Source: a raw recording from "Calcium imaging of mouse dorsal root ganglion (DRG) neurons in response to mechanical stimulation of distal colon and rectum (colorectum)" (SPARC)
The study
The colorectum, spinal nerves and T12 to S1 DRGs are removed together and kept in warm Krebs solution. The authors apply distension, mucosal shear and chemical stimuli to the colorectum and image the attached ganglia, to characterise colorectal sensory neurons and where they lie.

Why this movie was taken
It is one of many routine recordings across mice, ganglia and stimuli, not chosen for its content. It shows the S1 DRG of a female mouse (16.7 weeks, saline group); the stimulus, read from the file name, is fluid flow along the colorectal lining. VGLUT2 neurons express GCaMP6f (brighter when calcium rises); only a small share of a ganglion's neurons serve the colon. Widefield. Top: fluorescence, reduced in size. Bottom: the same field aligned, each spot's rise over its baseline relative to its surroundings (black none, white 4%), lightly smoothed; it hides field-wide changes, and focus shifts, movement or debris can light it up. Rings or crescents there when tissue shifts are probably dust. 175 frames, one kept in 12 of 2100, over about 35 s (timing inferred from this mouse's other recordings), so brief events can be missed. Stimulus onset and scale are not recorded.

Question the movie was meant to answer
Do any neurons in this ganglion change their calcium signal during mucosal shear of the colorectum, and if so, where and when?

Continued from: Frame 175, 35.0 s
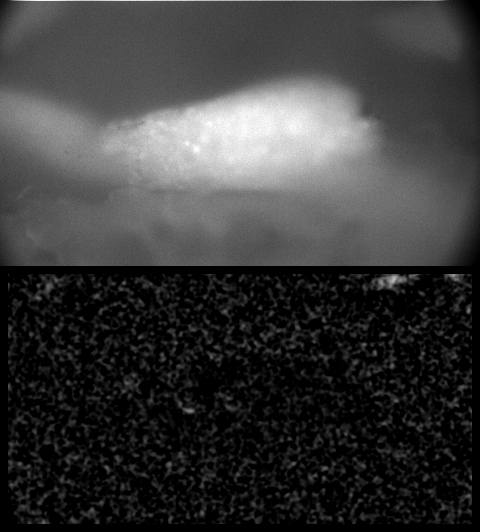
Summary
S1 sensory neurons send one axon branch toward peripheral targets and the other toward the spinal cord. When spikes invade the soma, calcium enters and GCaMP6f brightens. Three somata at the tapered end (strongest, upper and small neighbour) rose during each of four pulls on the ganglion: about 4.7–9.4, 11.0–15.9, 17.4–22.4 and 24.0–29.1 s. Most rises followed the pull by a few tenths of a second, and the falls took up to two seconds, some beginning before the recoil. These cells gained about 4–9% in local contrast, while 68 other visible bright spots, mostly somata, changed by about 1% or less, so refocusing does not explain them. Crescents and edge patches only mark the tissue moving past dust and the field border. A fourth soma fired intermittently and rose alone at 32.4–34.0 s with the ganglion still. A neuron beside the bright pair fluctuated about once every second or two until 10 s, mostly independently of the pulls. The swollen body showed no convincing response, and no soma was clearly active at the end.

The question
Yes, neurons change their calcium, but shear is probably not the stimulus. The frames at 6.2 and 18.5 s show the three responders, 15.9 s shows the fourth cell with them, and 33.8 s shows the fourth alone. The frames at 23.9 and 35.0 s show them near baseline. Four pulls of about 5 s, the first two growing in size, match this mouse's two recordings labelled distension, in which the same three somata rise with the steps, some only as blurred signals. Its two other shear recordings show one small early shift and no four-step pattern. Published work on this preparation used 5-s distension steps at 15, 30, 45 and 60 mmHg (PMC6513768). The file name's final letter may not mean shear; without a stimulus record this stays an inference.

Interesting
1. The recording may be a mislabelled graded distension. Its first number pair (lyr2_2) follows the mouse's distension files (lyr0_2, lyr1_2), whereas its shear files end in _3. Confidence is fairly high. Check the pressure and flow log. Rhythmic colorectal contraction is a weak alternative, since the published Krebs already contained nifedipine (PMC6513768).

2. The responders differ in adaptation. The strongest stayed bright through the rest at 16–17.3 s, yet faded from 25.7 s during the fourth pull while the upper cell held. It may fire on after strong stimuli and tire with repetition. All three answered the first, smallest pull, as low-threshold afferents would. Confidence is moderate, because clipping hides peaks. Repeat steps in random order, unclipped.

3. The fourth cell and the neuron beside the bright pair fire out of step with the pulls, perhaps spontaneously. Confidence is moderate; the second also fluctuates in the four other recordings of this ganglion examined. Record without stimulation, then block conduction in the spinal nerve.

4. Responders cluster toward the tapered end. In two recordings focused on the swollen body its somata are well resolved and mostly silent, so this is not just better focus. Confidence is moderate for one ganglion. Label colorectal neurons retrogradely and map them.

